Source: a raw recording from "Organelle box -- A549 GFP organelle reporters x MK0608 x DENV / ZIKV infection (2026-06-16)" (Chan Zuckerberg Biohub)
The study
Live A549 human lung adenocarcinoma cells carrying one GFP organelle marker and one mCherry virus reporter are filmed with or without dengue or Zika virus, and with MK-0608 (an inhibitor of viral genome replication) or DMSO vehicle, as a collection comparing organelles and infection reporters across conditions.

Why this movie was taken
It is one of 9 fields of the uninfected, drug-treated control (MK-0608, 30 uM); fields of one well may overlap. Top left: GFP-tagged G3BP1, a stress-granule marker (maximum projection, which may not span the whole cell depth). Top right: label-free phase, one plane. Bottom left: mCherry pAL17, a ZIKV translocation sensor; from general knowledge, such sensors are anchored in the ER and move into the nucleus when cut by the viral protease. Bottom right: merge, GFP green, mCherry magenta. Spinning-disk confocal, 0.353 µm per pixel. Only 4 frames, at 0, 6, 12 and 18 h after the first; drug-addition time is not stated. Events between frames are unseen. Contrast is fixed, gamma 0.7, bright parts can saturate; bleaching, drift and focus are uncorrected.

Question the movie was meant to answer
Without virus but with MK-0608, how do G3BP1 distribution, the sensor's location and the cells' number and shape compare across the four time points?

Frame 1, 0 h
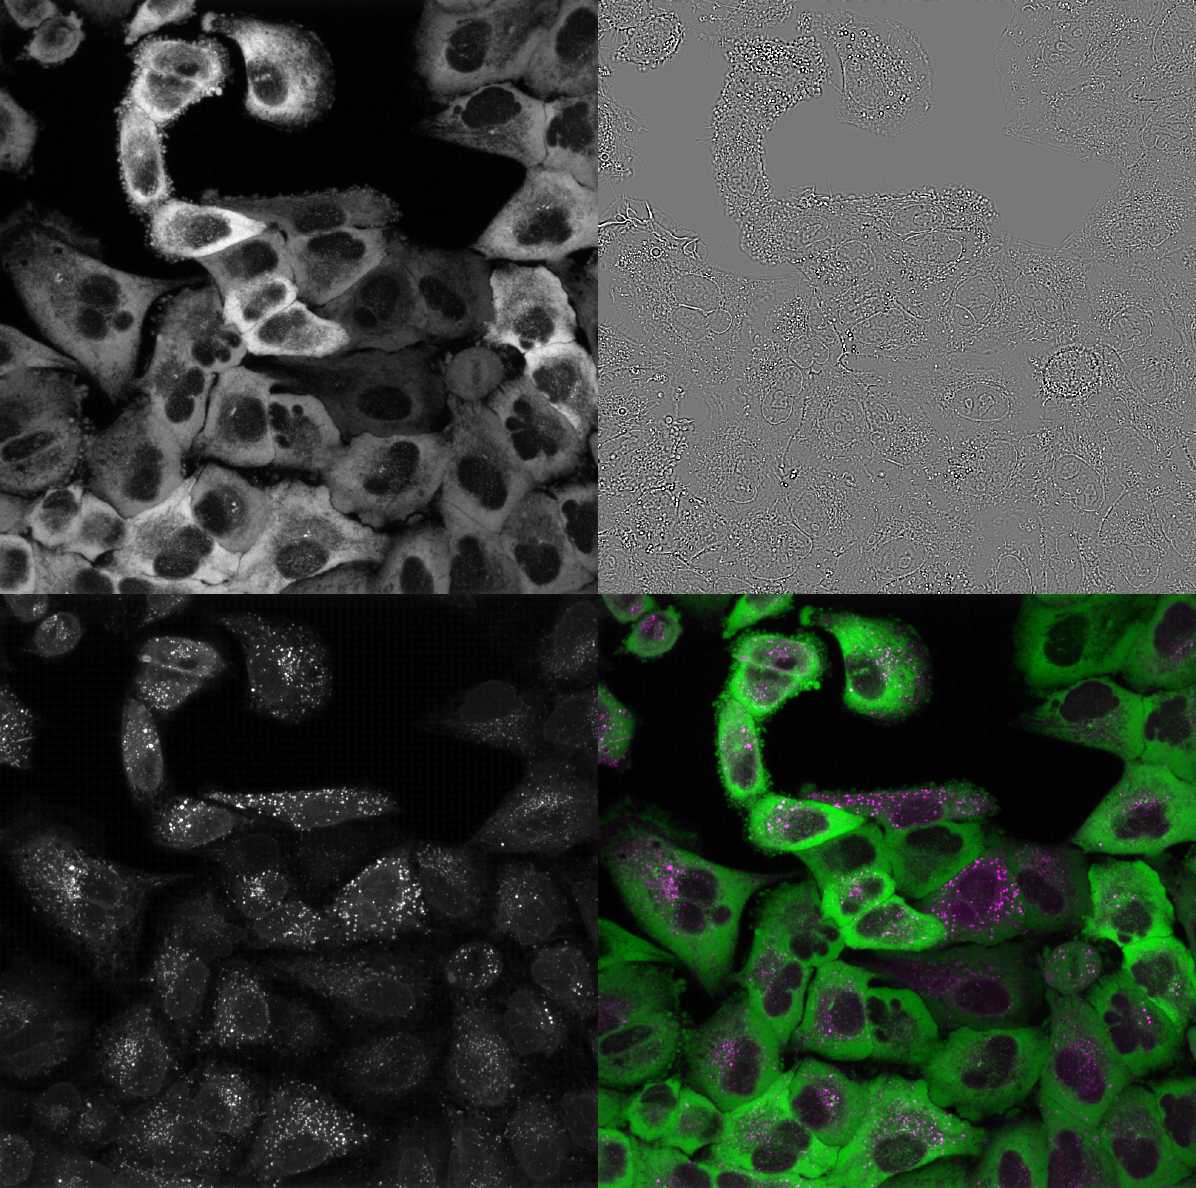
These A549 lung carcinoma cells have no virus, so the experiment asks what MK-0608 and the reporters do on their own. MK-0608 (7-deaza-2'-C-methyladenosine) is an adenosine analogue that blocks Zika replication through the viral polymerase (PMC4862633), and here it has no viral polymerase to act on. G3BP1 is an RNA-binding protein that normally stays dispersed in the cytosol; when translation initiation stalls, it condenses with untranslated mRNA into stress granules. The pAL17 sensor should stay tethered to the ER unless Zika protease frees it to enter the nucleus.

At this point the cells are largely unstressed by the G3BP1 criterion: it fills the cytoplasm smoothly and is excluded from nuclei, with only a few small foci in scattered cells. Its level differs widely between neighbours, probably reflecting uneven expression. The sensor is mostly in cytoplasmic puncta, often beside the nucleus, with a weak diffuse signal and a faint rim around many nuclei, as expected for ER-anchored protein in the nuclear envelope. The puncta are more than a plain ER network and may be lysosomes, where mCherry resists degradation, or aggregates.

The cells form a patchy monolayer around an open gap, and they are cycling. One rounded cell is in mitosis, apparently metaphase: it has no nuclear void, and a narrow central bar, probably the chromosome plate seen edge-on, excludes both G3BP1 and the sensor. Cells in the chain bordering the gap have knobbly, blebbed margins, and several cells have lobed or multiple nuclei. With drug timing unknown, none of this can yet be assigned to MK-0608.

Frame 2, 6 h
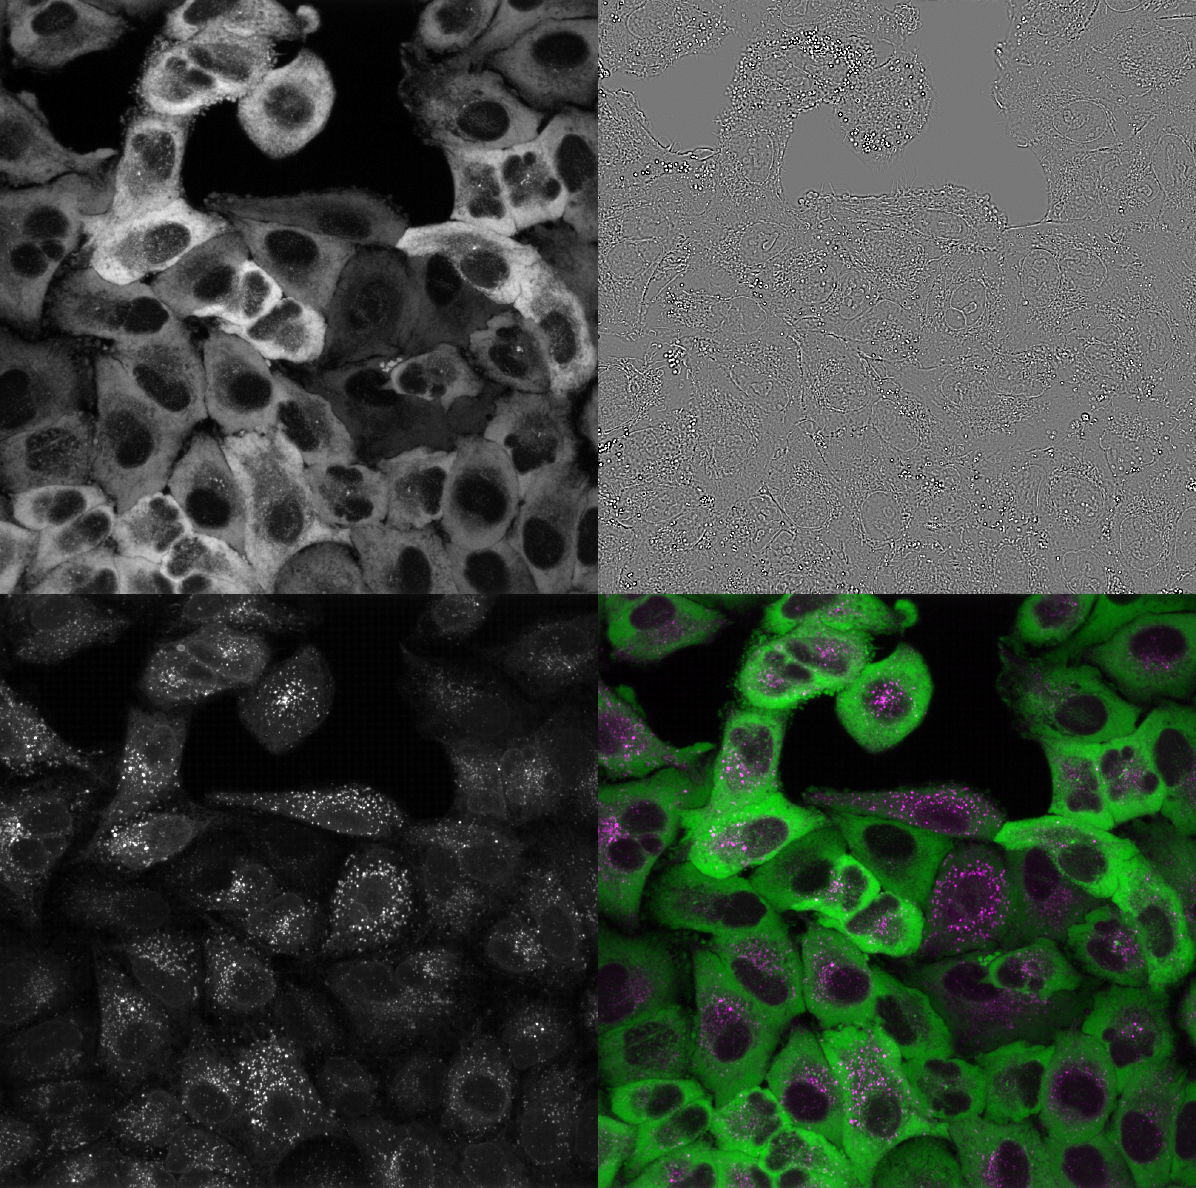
The monolayer is still motile and adherent after six hours, and it is partly closing its gaps: cell-free area falls from about 18% to 10% of the field. Cells beside the bordering chain have moved or spread into the space on its outer side, and the chain's middle cells are broader and smoother. Blebbing is therefore at least partly reversible there, although the upper pair still has knobbly margins. The crescent-shaped cell has become compact, with its sensor puncta gathered over the nucleus, probably as its cytoplasm and organelles reorganised with the shape change.

The metaphase cell is gone, so it has probably left mitosis, although death or movement was not excluded by the sampling. A spread cell with a lobed nucleus and higher G3BP1 than the cell beneath it lies close to the former place. It may be a daughter, or the undivided cell after failed cytokinesis, since no matching sister is identifiable; a neighbour moving in is also possible.

G3BP1 remains diffuse with only sparse small foci, so there is no sign of widespread translational arrest. The sensor stays mainly in cytoplasmic puncta without nuclear accumulation, as expected without viral protease. The cells look somewhat more crowded, but migration into view could explain that as well as division.

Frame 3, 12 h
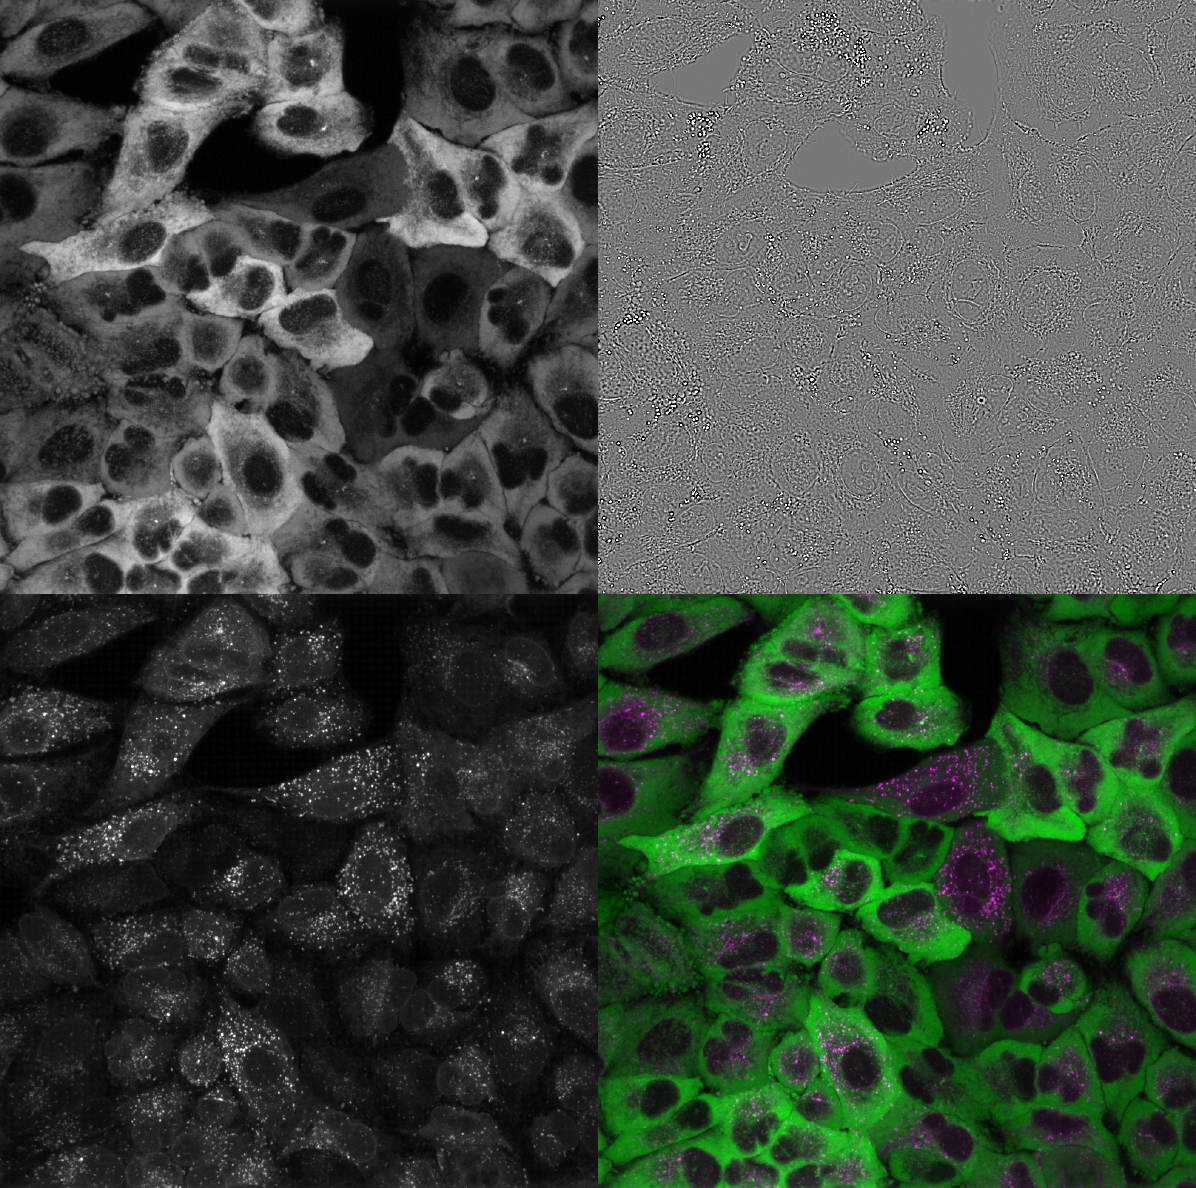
The monolayer keeps filling its gap, now probably by proliferation as well as migration; cell-free area halves again, to about 5% of the field. The compact, formerly crescent-shaped cell has been replaced by two adjoining cells of similar G3BP1 level, most simply its daughters. Below the gap, a cell with one oval nucleus has likewise given way to two smaller cells, and so has the neighbouring cell with equally dim sensor. These divisions fell between frames, so neighbours moving in cannot be excluded. The low-G3BP1 cell on the gap's lower edge has broadened toward its neighbours and lost most of its marginal blebs, while blebs densely cover another cell at the monolayer's left side, where some margins were already blebbed at the start.

Lobed or multiple nuclei remain common, including in some of the presumed daughters, without a clear rise in their share. Faulty chromosome segregation, failed cytokinesis or simple folding could cause this. Uninfected vehicle-treated cells show such nuclei about as often, so MK-0608 is not needed to explain them.

G3BP1 stays diffuse, with a few small foci, some in nuclear indentations, rather than the many granules expected of a stress response. The sensor remains in cytoplasmic puncta, with no sign of cleavage.

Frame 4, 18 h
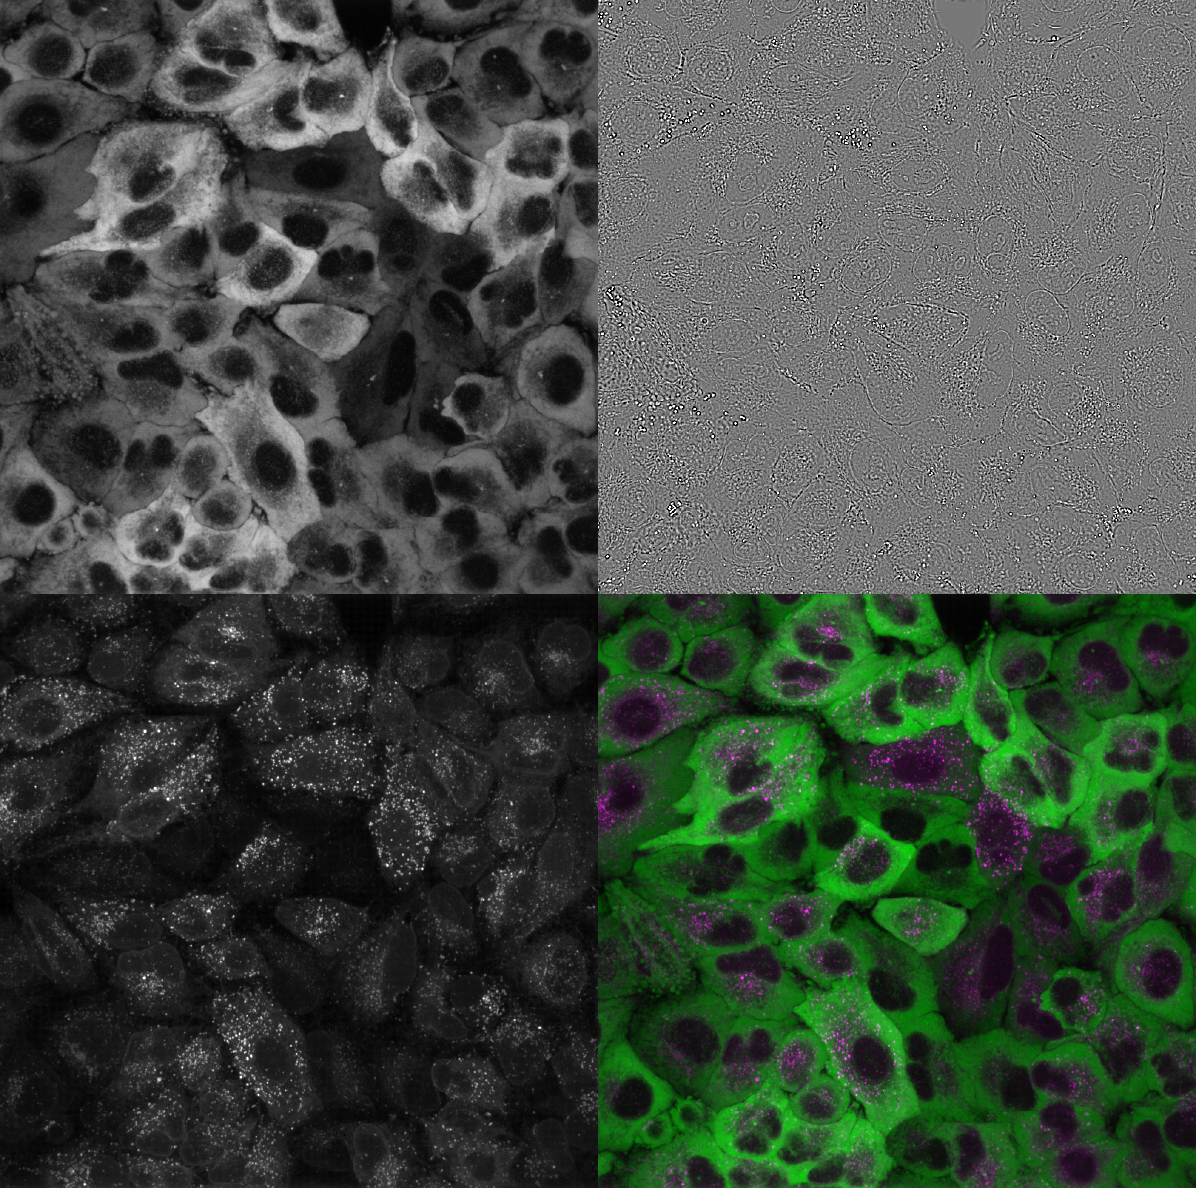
The monolayer has nearly sealed its gap, leaving under 1% of the field open, with cells moving together and packing more tightly. The two presumed daughters have shifted into the space and now meet the low-G3BP1 cell, which has lost its long tapered end and become broader. The chain's lower two cells also pack side by side. Two other low-G3BP1 cells below the former gap have each given way to two: one that held several nuclear bodies now has a border between two nucleated parts, and a pair has replaced its neighbour. Their rare low G3BP1 level suggests that these are daughters. Nuclei in view number about 75, against about 50 at the start, so proliferation probably contributes, although cells also cross the field's borders.

G3BP1 remains mostly diffuse, with sparse small foci, giving no sign of sustained stress-granule formation at the sampled times. One compact, bright cell below the former gap no longer shows a clear nuclear void. It has no chromosome plate like that of the metaphase cell at the start, so cytoplasm over its nucleus or early mitosis could explain this. Lobed, folded or paired nuclei persist, as they do in vehicle-treated cells, so they do not point to MK-0608.

The sensor stays mainly in cytoplasmic puncta. Faint signal over some nuclei was present at the start and has not grown, so it does not indicate new cleavage. Overall, the drug-treated culture remains adherent and motile, without widespread death; heavy blebbing persists on the cell at the left side.

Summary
Uninfected A549 cells under MK-0608 behaved as a living, motile, cycling epithelium. With no viral polymerase to block, any effect of the drug here would be on the host cells. G3BP1 condenses into stress granules when translation initiation stalls, and pAL17 should enter the nucleus only after viral protease cuts it.

At 0 h the cells bordered an open gap, several had blebbed margins, and one rounded cell was apparently in metaphase. By 6 h they had spread into part of the gap, some margins had smoothed, and the metaphase cell was gone. By 12 h the formerly crescent-shaped cell had been replaced by two adjoining cells, probably daughters, and other single cells by pairs. By 18 h the gap was nearly sealed: cell-free area fell from about 18% of the field to 10%, 5% and under 1%. Migration clearly closed the space; division probably contributed, although no division was followed from metaphase to two daughters.

Throughout, G3BP1 stayed mostly diffuse in the cytoplasm, and the sensor stayed mainly in cytoplasmic puncta. Lobed or multiple nuclei were present from the start, without a clear rise in their share.

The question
All four frames show mostly diffuse cytoplasmic G3BP1 with sparse small foci, as numerous as in uninfected DMSO fields. A Zika-infected DMSO field had roughly five times as many or more by 12 and 18 h, so no widespread stress-granule response was present here; brief granules between frames would be missed. The sensor stays mainly in cytoplasmic puncta without nuclear accumulation: median signal over nuclei stays about equal to that of the surrounding cytoplasm at every time, whereas in the infected field it roughly doubles. Weak nuclear overlap was already there at 0 h, and out-of-focus cytoplasm may add to it.

Cell number rises from about 50 to about 75 between 0 and 18 h by hand count, but cells cross the field's borders. Shapes change from spread or blebbed cells around a gap to tightly packed ones. Two fields of a DMSO well also close their gaps, crowd and divide, so nothing here points to a visible effect of MK-0608. A subtle effect would need more wells and pre-drug frames.

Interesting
Lobed, paired or clustered nuclei occur in many cells at all times, and about as often under DMSO. They are probably a feature of this cell line rather than of the drug. Faulty segregation, failed cytokinesis or nuclear folding could cause them. The observation is firm; the cause is uncertain. A DNA or histone label filmed every few minutes would distinguish them.

A small, brighter G3BP1 cell seems to lie on or within the low-G3BP1 cell below the gap at 6 and 12 h, and still sits against low-G3BP1 cells at 18 h, near where the metaphase cell was at 0 h. It could be a daughter re-spreading over its neighbour, or be engulfed by it (entosis). Confidence in engulfment is low, because a projection cannot separate the two. Z-stacks with a membrane dye would.

Some cells carry small G3BP1 foci in nuclear indentations, under DMSO as well. These could be minor stress granules, aggregates or material near the centrosome. The foci are fairly clear, but their identity is a guess. Co-staining for TIA1, poly(A) RNA and pericentrin, plus a cycloheximide test, would help identify them.

